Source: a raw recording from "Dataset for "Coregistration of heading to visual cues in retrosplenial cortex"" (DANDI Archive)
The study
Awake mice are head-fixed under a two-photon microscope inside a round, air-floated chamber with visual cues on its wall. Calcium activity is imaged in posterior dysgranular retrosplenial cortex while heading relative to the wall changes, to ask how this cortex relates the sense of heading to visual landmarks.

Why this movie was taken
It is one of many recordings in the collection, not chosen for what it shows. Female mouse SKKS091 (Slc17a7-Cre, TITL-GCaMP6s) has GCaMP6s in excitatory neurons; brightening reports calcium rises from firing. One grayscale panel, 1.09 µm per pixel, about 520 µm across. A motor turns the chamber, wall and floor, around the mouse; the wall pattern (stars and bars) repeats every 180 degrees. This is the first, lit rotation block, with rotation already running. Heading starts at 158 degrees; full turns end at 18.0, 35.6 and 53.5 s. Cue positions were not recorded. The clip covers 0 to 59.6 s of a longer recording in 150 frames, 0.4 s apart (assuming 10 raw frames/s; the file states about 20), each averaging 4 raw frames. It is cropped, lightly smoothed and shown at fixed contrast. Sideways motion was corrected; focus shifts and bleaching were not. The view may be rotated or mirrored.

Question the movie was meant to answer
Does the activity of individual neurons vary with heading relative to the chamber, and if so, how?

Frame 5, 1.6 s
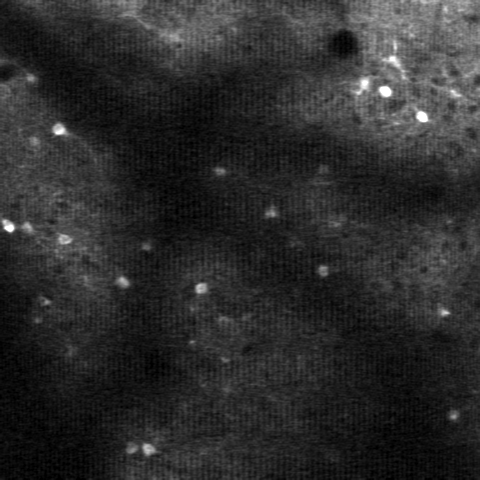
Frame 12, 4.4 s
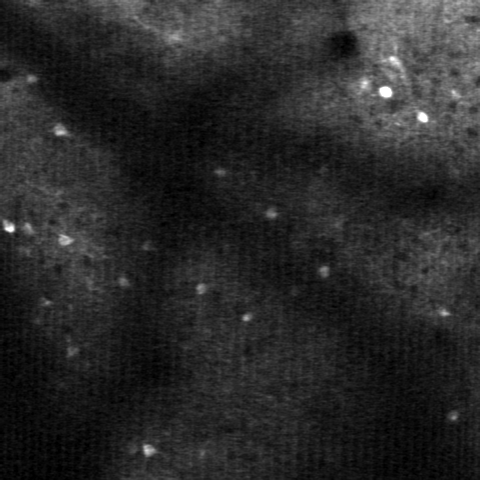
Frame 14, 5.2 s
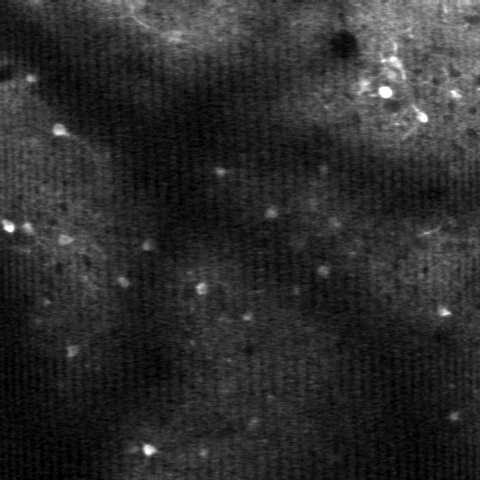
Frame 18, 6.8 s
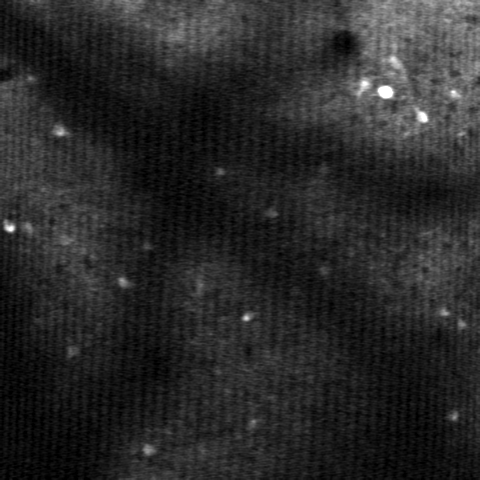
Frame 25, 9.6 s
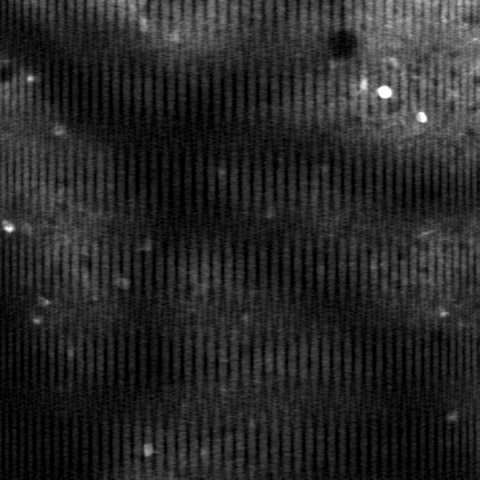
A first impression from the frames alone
Several focus returns follow a rhythm of about 9.8 s, close to 0.1 Hz, which is slower than the half-turn. The notes list refocusing at 1.6, 11.6, 20.8, 30.8, 39.2 and 50.4 s, a mean spacing of about 9.8 s. Half a turn takes about 8.9 s. Over five cycles the mismatch is about 4 s, or roughly 80 degrees of rotation, so this sequence slides through heading instead of staying locked to it. Slow vascular oscillations near 0.1 Hz are known in awake cortex. Vessel or arousal-linked tissue displacement is therefore a possible cause (inference) and could mimic a half-turn tuned response over one or two turns. Caveats: other sharpenings fall outside the sequence (5.2, 27.2, 34.0, 37.2, 54.8 s), these times were picked by eye, and the frame rate is uncertain, so the true frequency could differ.

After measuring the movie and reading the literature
Irregular brightening, no demonstrated focus rhythm
Moments that looked like the picture refocusing every 10 seconds are irregularly spaced, and most look more like nerve cells and their branches brightening together than like a change of focus.

Retrosplenial neuropil in this clip brightens in bursts: fine dendrites appear, dark cell shadows stand out and several somata light up. The first reader took six such moments, about 9.8 s apart, for rhythmic refocusing.

The decisive test, a z-stack or structural colour, cannot be run. The spectral test is also weak: a 9.8 s train added at 9% amplitude was found in under a third of runs. Its negative result here (p = 0.78 for brightness, 0.22 for a focus residual) says little.

The rhythm fails on counts instead. There are 11 objective onsets; five of the six listed times match one. Their intervals run from 2.4 to 12.8 s, CV 0.62. The reader listed 11 sharpenings and kept six; random events with the same freedom give so regular a six in 16% of simulations. A rhythm is thus undemonstrated, not disproved.

Focus change is a poor description of most onsets. In 7 of 11, at least 80% of changed structures brighten; this happens at 2 of 46 other times, in 2 of 12 mildly and 0 of 12 strongly simulated refocusings. The remaining 4 of 11 are mixed. Static contrast rises at every onset, but not beyond what brightness predicts: no onset exceeds 1.2 SD, while a 1.5 px blur shifts the index by 3.7 SD. That correction would hide a focus shift locked to brightness.

A mean of 14.7 of 37 cells rise per onset against 6.8 at random times, partly expected because onsets were chosen for brightness. Cell patterns mostly differ (mean r = 0.10), but three early onsets share cells (0.43 to 0.66), which a repeated plane could also give. One neuron fills over about a second and stays lit after the burst. I favour synchronous calcium events for those seven onsets (about 80%). Their trigger is untested.

All five other movies have irregular onsets. Rising cells outnumber falling ones twofold in three of five; in the other two, motion is likely mixed in. In one other mouse, 6 of 6 onsets with the chamber still favour rising cells, so rotation was not needed there.

Processing matters. Each frame averages four raw frames, blurring brief jitter; rigid registration leaves axial shifts; the clip covers 600 of 7550 raw frames, about six cycles, too few for a slow rhythm. Stripes vary in time. Averaging is unlikely to produce cell-specific rises, but so short an excerpt makes chance regularity easy.

Coherent neuropil fluctuation is known (PMC5519560). The passages read in the source paper report no such rhythm. This is a hand-picked pattern in ordinary irregular activity.

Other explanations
1. Axial tissue shift as main cause: about 12%; as a small addition about 40%. For: shared cells in three onsets, slow contrast decline, 4 of 11 onsets with mixed changes, running-linked z shifts known (PMC7318612). Against: checks. Decisive test (z-stack or structural colour) cannot be run.
2. Vascular oscillation near 0.1 Hz: about 4%. Vessel-disc area is uncorrelated with brightness (r = 0.02). Its largest component is at 17.8 s, near a full turn, over about three cycles and untested for significance; wide-vessel width was too noisy.
3. Additive light leak as sole cause: about 2%. Steps grow with tissue brightness (dark bins +28 to 49, bright bins +76 to 281 raw units at 11 of 11 onsets). A small additive part is not excluded.
4. Heading-locked response: onset R = 0.20 at half-turn, 0.39 at full turn (11 onsets). Autocorrelation at 17.6 s is 0.15 here and 0.29 in 5668. Not excluded by three turns.

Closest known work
Nearest: PMC5519560 (opened, passages): neuropil calcium fluctuations in mouse V1 coherent over at least 200 µm. Same: broad synchronous neuropil signal. Differs: V1, gratings, light anaesthesia or quiet wakefulness. Nothing new is left beyond another cortical area.
PMC7438634 (opened, passages): RSC neurons more locomotion-modulated than V1; running not measured here.
PMC7318612 (opened, passages): z shifts of several microns in running mice alter fluorescence; measured with vessel dye, not possible here.
PMC11023696 (opened, passages): vasomotion near 0.1 Hz and vessel-shadow imaging in awake mice; no such rhythm demonstrated here.
PMC10238096 (abstract only): arousal-linked axonal activity across dorsal cortex.

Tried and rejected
Spectral test as decisive evidence: dropped, because injected rhythms were mostly missed. Texture standard deviation as focus index: stripes and noise. Static hole contrast as a pure z index: tracks surrounding brightness, r = 0.98 to 0.99 in three segments and 0.82 in the fourth. Large-vessel width: too noisy. Cross-correlation shifts in the main movie flagged seven frames from 4.8 to 12.0 s; probably stripes, but real residual shift there is not excluded. Other-movie spectra: 5672 has a peak at 2.6 s (global p = 0.002), not pursued, unrelated to 9.8 s. In 5706, 3.6 s and 42.0 s onsets have more cells falling than rising (9/12, 8/14), as do several in 5665 (8/12, 8/13) and one each in 5668 and 5634, so motion contributes in the dataset.

